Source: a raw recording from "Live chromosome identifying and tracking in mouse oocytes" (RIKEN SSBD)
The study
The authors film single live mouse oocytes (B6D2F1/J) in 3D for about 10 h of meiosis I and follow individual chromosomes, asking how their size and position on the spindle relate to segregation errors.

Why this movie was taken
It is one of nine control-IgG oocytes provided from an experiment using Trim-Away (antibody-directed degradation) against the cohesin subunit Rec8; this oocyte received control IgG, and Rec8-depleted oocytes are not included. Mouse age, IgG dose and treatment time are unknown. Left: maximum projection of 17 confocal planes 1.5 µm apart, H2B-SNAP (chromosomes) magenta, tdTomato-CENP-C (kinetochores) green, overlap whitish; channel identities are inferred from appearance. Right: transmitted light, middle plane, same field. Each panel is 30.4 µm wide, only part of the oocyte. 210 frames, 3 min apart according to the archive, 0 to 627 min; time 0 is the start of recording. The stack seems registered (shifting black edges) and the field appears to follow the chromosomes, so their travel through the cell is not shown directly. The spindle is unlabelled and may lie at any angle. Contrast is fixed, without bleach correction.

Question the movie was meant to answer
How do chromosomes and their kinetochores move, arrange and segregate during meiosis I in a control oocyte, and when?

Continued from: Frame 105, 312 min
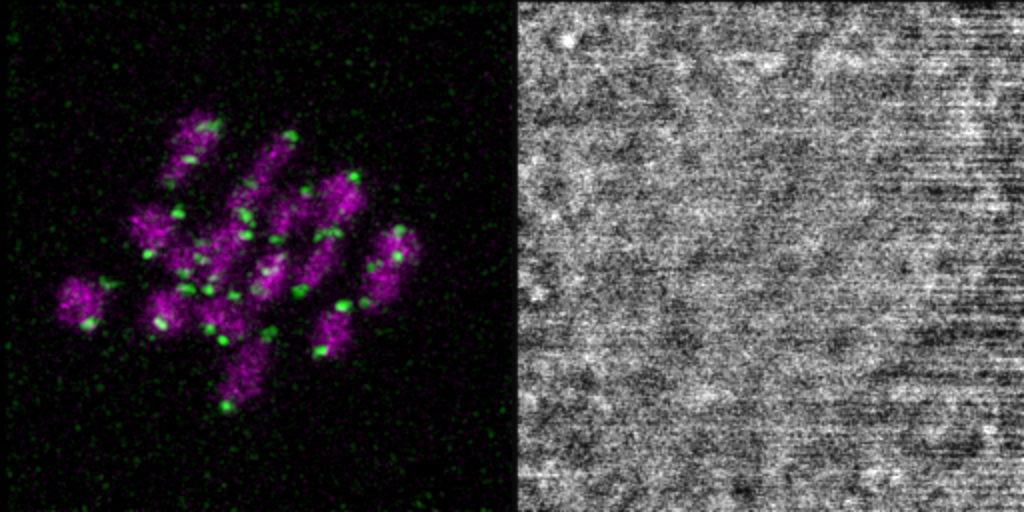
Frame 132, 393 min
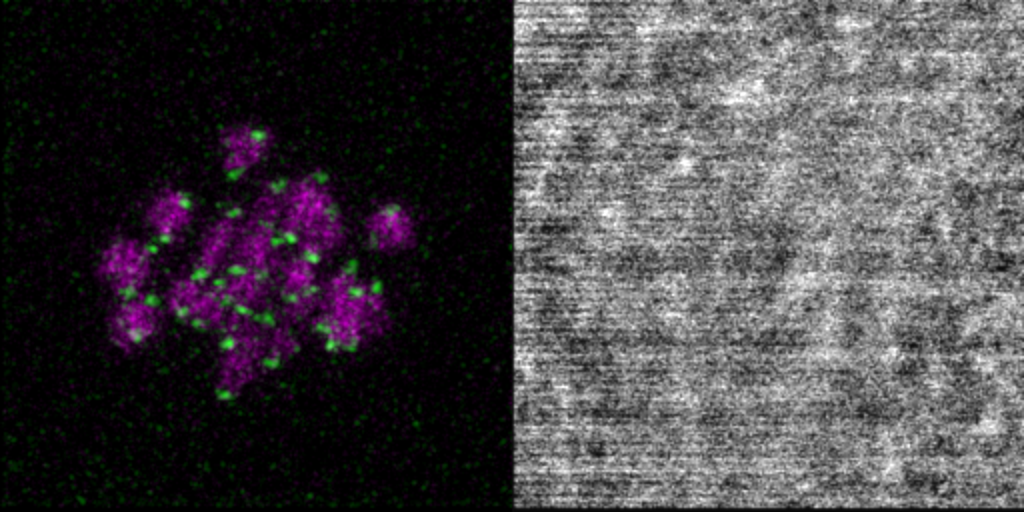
The bivalents remain in a prolonged prometaphase-like state more than six hours after nuclear breakdown, with homologs still joined. The left straggler draws in between 324 and 354 min and then stays beside its neighbours, so the faulty attachment I suspected at 312 min was probably corrected or only temporary. Others behave oppositely: a right-hand body emerges from overlap by 354 min and remains apart, and the top compact body, already clear of its neighbours at 318 to 333 min, stands off again by 369 min, still with CENP-C foci at opposite ends. That arrangement fits a bioriented bivalent lying off the equator.

Tension seems to differ with position. Drawn-out, parallel bivalents occupy the middle of the group through 366 min, whereas several outer bodies are compact, their end foci only about 2.5 to 3 µm apart at both 363 and 393 min, so they have not newly shortened. In other mouse oocytes, bivalents in the inner region of the spindle equator stretch earlier than those in the outer region (PMC12457643). The middle bivalents overlap too much by 393 min to say whether they shorten or tilt. The group still spans roughly 15–16 µm along the apparent axis, so no tight plate is demonstrated.

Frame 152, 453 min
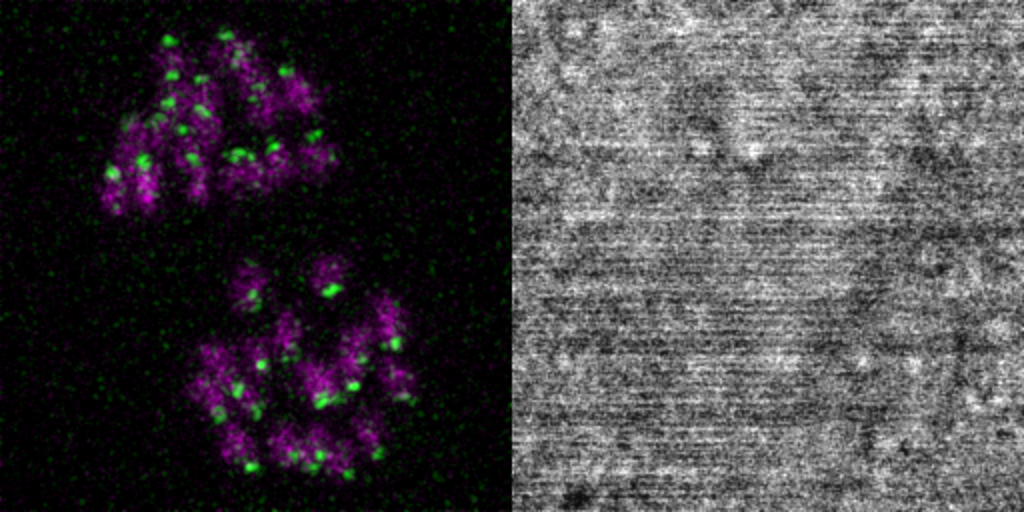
Anaphase I begins between 447 and 450 min, roughly 7.3 hours after nuclear breakdown. At 447 min there is one compact group; at 450 min it lengthens from about 15 to 18 µm and opens as CENP-C foci move outward, and by 453 min it has become two sets, their centres about 15–16 µm apart in projection. CENP-C foci mostly lead toward opposite poles, with chromatin trailing inward. Separase cleavage of arm Rec8, after APC/C activation, probably released the homologs; foci that remain single or closely paired fit sister kinetochores moving together under centromeric protection.

Shortly before this, the middle bivalents look drawn out and parallel again by 423–432 min, while several outer ones stay compact with end foci under about 3 µm apart, so the positional difference I noted at 393 min lasts almost to segregation. By 444 min the group tightens from about 18 to 14 µm along the spindle axis, and the top off-equator bivalent draws in. No thin plate appears, though tilt may hide one: each separated set is still 10–13 µm deep.

Two chromosomes trail at the inner edge of the lower set, but their foci face its pole, so they are probably following. Overlap prevents checking for 20 per set.

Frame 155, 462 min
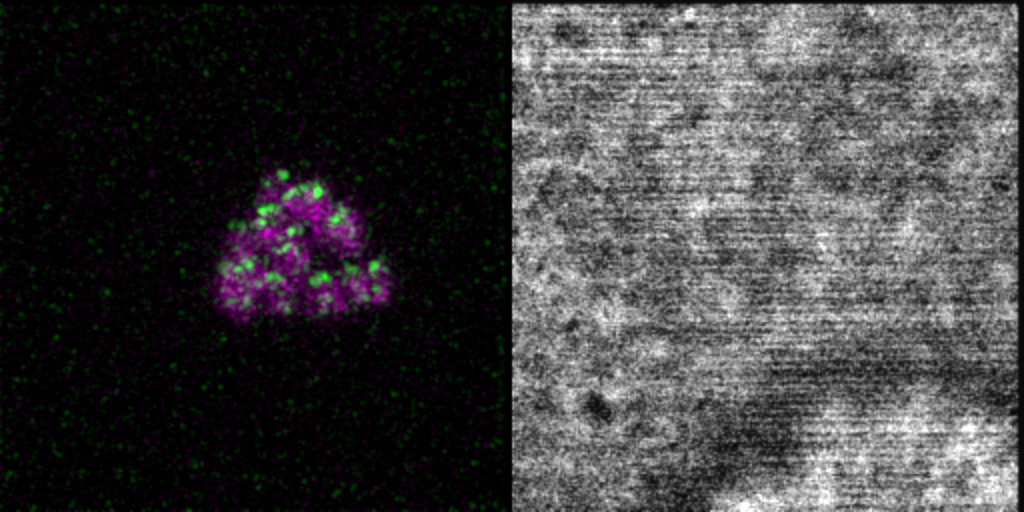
Anaphase I proceeds quickly: the homologous sets move from about 15–16 µm apart to at least 20 µm by 456 min, more than 1.5 µm/min in projection, as spindle elongation and kinetochore-microtubule pulling would produce together. The two trailing chromosomes have nearly closed up with the lower set, supporting my view that they were following, and no chromatin is visible between the sets.

By 459 min only one set remains in view, probably the upper one, given its triangular outline and mostly outward-leading CENP-C foci. The other has probably left the field, not vanished. The remaining set compacts from about 14 to 10 µm wide, perhaps as its kinetochores converge on a pole.

A curved boundary appears around the departing set at 456 min, its curvature suggesting a body roughly 20–30 µm across. This could be the forming polar body, making the tracked set the one retained in the egg. Its sudden appearance may partly reflect a depth shift, so completed extrusion is not shown.

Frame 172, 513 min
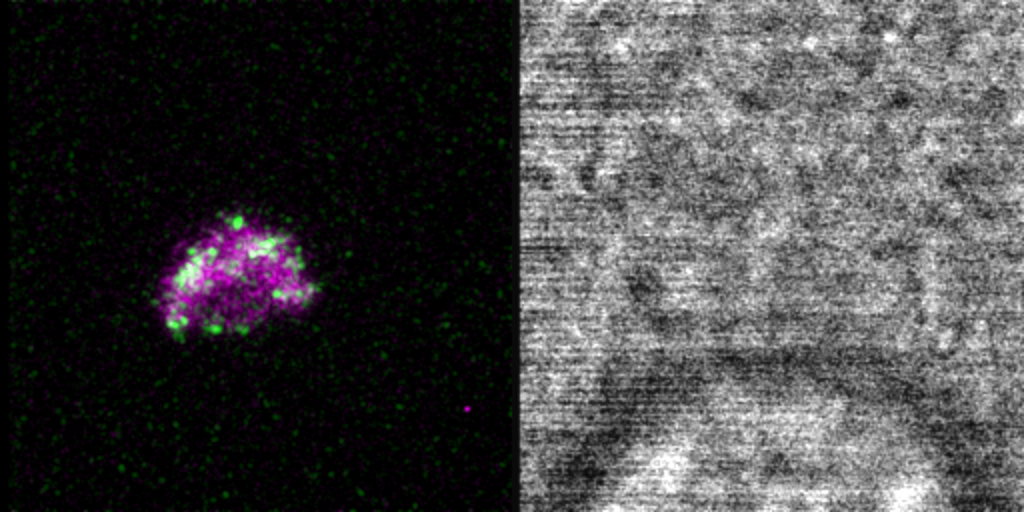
The chromosome set probably retained by the egg finishes its anaphase movement, then enters the short interval between the two divisions. By 480 min it forms a cap about 9 µm wide and 5.5 µm deep, with CENP-C foci mostly along its convex, poleward edge and H2B-marked arms trailing toward the departed set. This is the arrangement expected as paired sister kinetochores converge on one pole. From 495 min foci also appear on the opposite edge, and by 513 min they surround a dimmer centre while the cap thickens to about 6.5 µm. Relaxing poleward pull, with kinetochores re-engaging a new spindle, could explain this; so could rotation, or the slight decondensation seen in other mouse oocytes from about 40 min after anaphase onset (PMC6680117). Chromatin stays gathered and no nucleus forms, as usual between the two meiotic divisions.

The curved boundary persists, favouring a real polar body about 20 to 25 µm across over the depth shift I considered. It now lies within a few micrometres of the chromosomes, closer than at 480 min, perhaps as the central spindle shrinks, but complete abscission is not shown.

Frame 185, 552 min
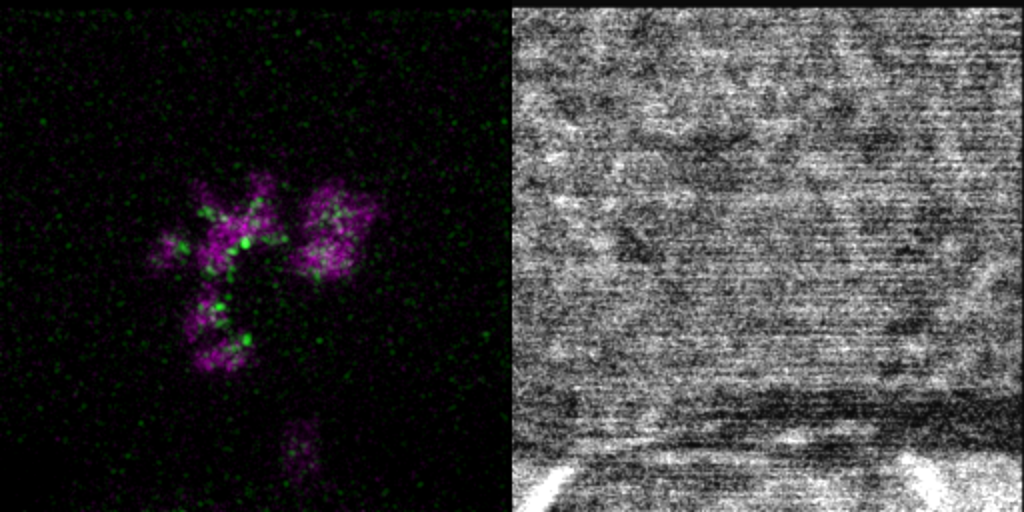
The egg's chromosomes spread apart and probably enter prometaphase II, about 1.5 hours after anaphase began. The compact cap stretches from about 525 min into a bar roughly 15 µm long by 540 min, bends into an arc, then breaks quickly into several clumps by 552 min. No nucleus forms. CENP-C foci on much of the arc now line its concave side while H2B-marked arms splay outward, reversing the arrangement at 480 min. This suggests kinetochores gathering around a new microtubule mass, as in early meiosis I, though no spindle is labelled. It favours my 513 min guess of re-engagement; rotation alone would not disperse the set. The right-hand clump lacks this clear polarity.

The closeness to the polar-body boundary that I noted at 513 min did not last: the chromosomes move away by 534 min, then the boundary partly returns. A faint chromatin patch near it from 546 min is probably polar-body chromatin entering the stack, though a lost chromosome cannot be excluded.

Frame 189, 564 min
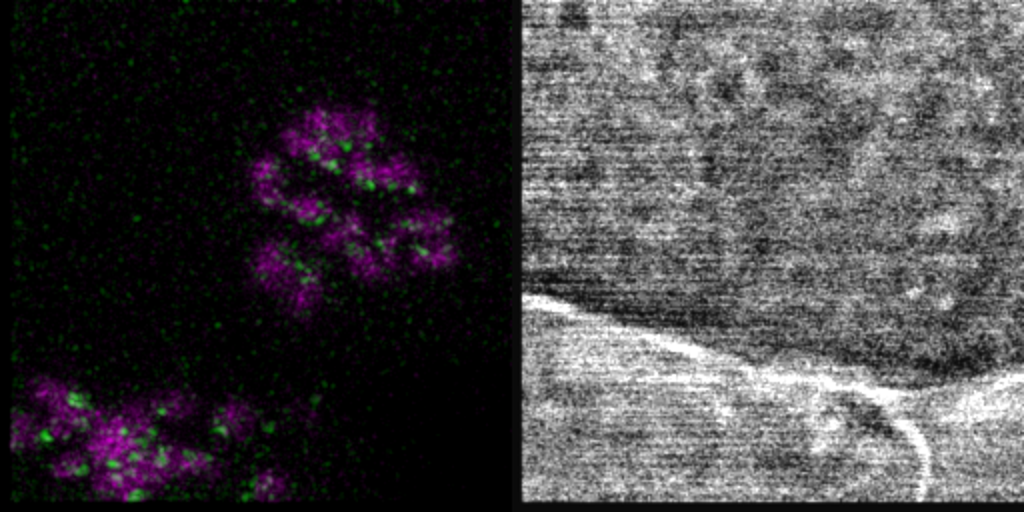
The egg's chromosomes keep separating as prometaphase II probably proceeds. The right-hand clump opens by 555 to 558 min, and the arc becomes an open ring with many CENP-C foci facing its hollow. This extends the polarity I found missing there at 552 min, and fits kinetochores gathering around a forming, unlabelled spindle. By 561 to 564 min chromosomes also cross the hollow. The group stays about 12 to 13 µm wide, so chromosomes are rearranging rather than scattering, and no metaphase II plate has formed.

The other homologous set returns to view as the field or oocyte shifts. It lies within the polar-body outline, in condensed clumps with CENP-C foci spanning at least 16 µm, so it too has dispersed without visibly forming a nucleus. This makes the faint patch more likely polar-body chromatin than a lost chromosome.

A sharp boundary now separates the cells, with a cleft where their surfaces meet. Extrusion is therefore well supported, although one plane cannot exclude a remaining midbody bridge.

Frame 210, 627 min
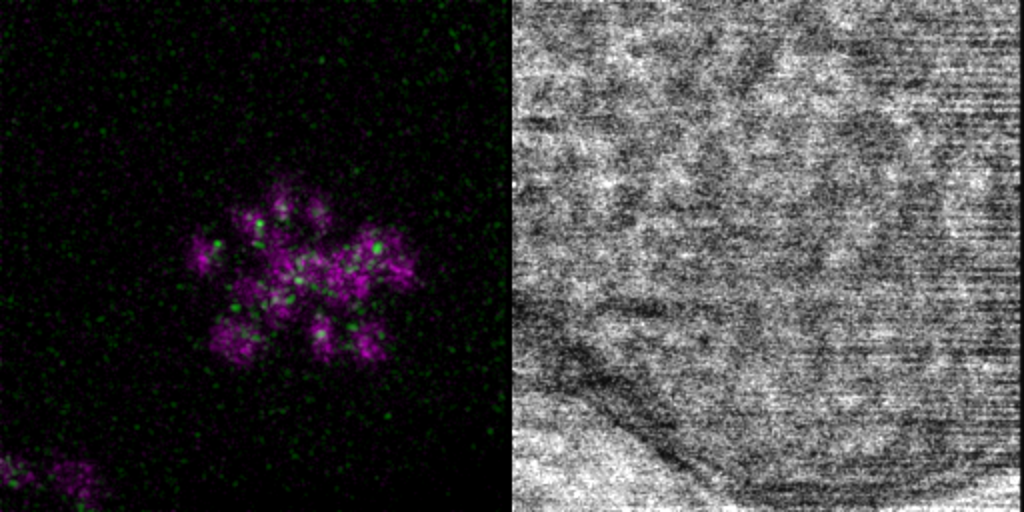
The presumed egg's chromosomes resolve into individual bodies, probably dyads (sister chromatids joined at the centromere), as prometaphase II continues almost three hours after anaphase I began. By 576 to 585 min the open ring fills into a disc about 12 µm wide with some 16 to 18 distinguishable bodies, near the expected 20, though overlap prevents an exact count. Kinetochores keep the inward polarity of 564 min: through 621 min CENP-C foci lie on average 10 to 20% closer to the disc's centre than the H2B signal, whose arms splay outward, and only in the last two frames is this less clear. Chromosomes around a spindle seen roughly along its axis would look like this rosette, with centromeres pulled in and arms pushed out, but so could dyads ringed around a microtubule mass not yet bipolar; the spindle is unlabelled.

Between 618 and 627 min several bodies crowd into a central oblique band, with others above and below. This may be early congression or a change of view, but the group still spans 11 to 13 µm, so no metaphase II plate is shown.

The polar-body chromosomes stay separate and disorganised; one part gathers into a rounded, blurred mass by 594 min, clumping or perhaps decondensing. The cell boundary persists, and the two sets do not rejoin before recording ends.

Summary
Meiosis I halves the chromosome number by pulling linked homologs to opposite spindle poles. Crossovers and arm Rec8 resist that pull until separase cuts Rec8, and protected centromeric cohesin keeps sister chromatids together. Here the nucleus loses its free CENP-C between 9 and 12 min and its nucleolus by 15 min, and bivalents condense and separate by about 108 min. Many outer bivalents first hold their CENP-C foci inward, probably around an unlabelled microtubule mass. From about 132 min, bivalents stretch between opposed foci, and most visible ones look bioriented by 258 to 312 min. Middle bivalents are drawn out while several outer ones stay compact until shortly before segregation, and stragglers come and go. Homologs part between 447 and 450 min, 7.3 h after breakdown, and both sets then move apart within minutes. The tracked set compacts by 480 min and disperses by 552 min without visibly forming a nucleus, probably entering prometaphase II. A boundary separates the sets by 564 min. The tracked set is probably the egg's: the departing body bulges into its cell with a tighter curve (10 to 14 µm radius) than that cell's own free edge (mostly about 16 to 25 µm), though neither whole cell is in view.

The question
The movie answers it partly. Timing is clearest: envelope rupture lies between 9 and 12 min and anaphase onset between 447 and 450 min. Two other control oocytes from the set take about 7.1 to 7.2 h between the same events, but a third had not divided 9.5 h after its breakdown, so controls vary. Kinetochore rearrangement is also visible, from foci clustered around the nucleolus (0 min), to mostly inward-facing foci on outer bivalents (126 min), opposed foci on stretched bivalents (195 and 312 min), and foci leading toward opposite poles (453 min). From about 180 min some 40 CENP-C foci are detected, as expected for two per bivalent. Alignment remains uncertain because projection and spindle tilt can hide a plate. Segregation looks orderly, with two trailing chromosomes catching up by 456 min, but overlap prevents counting 20 per set, so accuracy is unproven. Controls without their Rec8-depleted counterparts cannot show what Rec8 contributes.

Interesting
1. Centromeres of outer bivalents face inward before biorientation (126 min), and after anaphase a clearer inward polarity lasts from about 552 to 621 min. Both divisions may begin with kinetochores gathering around a microtubule mass, although a spindle seen along its axis would also give centromeres in and arms out. My confidence is moderate that the polarity is real, low for its cause. Labelling tubulin and spindle poles, then measuring kinetochore direction in 3D, would test this.

2. Anaphase begins without a demonstrated tight plate, and an off-equator bivalent draws in only by 444 min. Meiosis I in oocytes is known to proceed despite rare misaligned bivalents (PMC3898714), and outer bivalents are known to stretch later than inner ones (PMC12457643), so the checkpoint may tolerate this, although tilt could hide a plate. My confidence is low. Realigning the original 3D data to the spindle axis, alongside Mad2 and securin reporters, would distinguish these.

3. The separated sets both disperse without visible nuclei, but part of the presumed polar-body set becomes a rounded, blurred mass by 594 min. The two cells may diverge in cell-cycle state, or chromosomes may simply clump or lose focus. My confidence is low. CDK1 activity and lamin reporters, with a membrane marker to settle which cell is the egg, would test this.

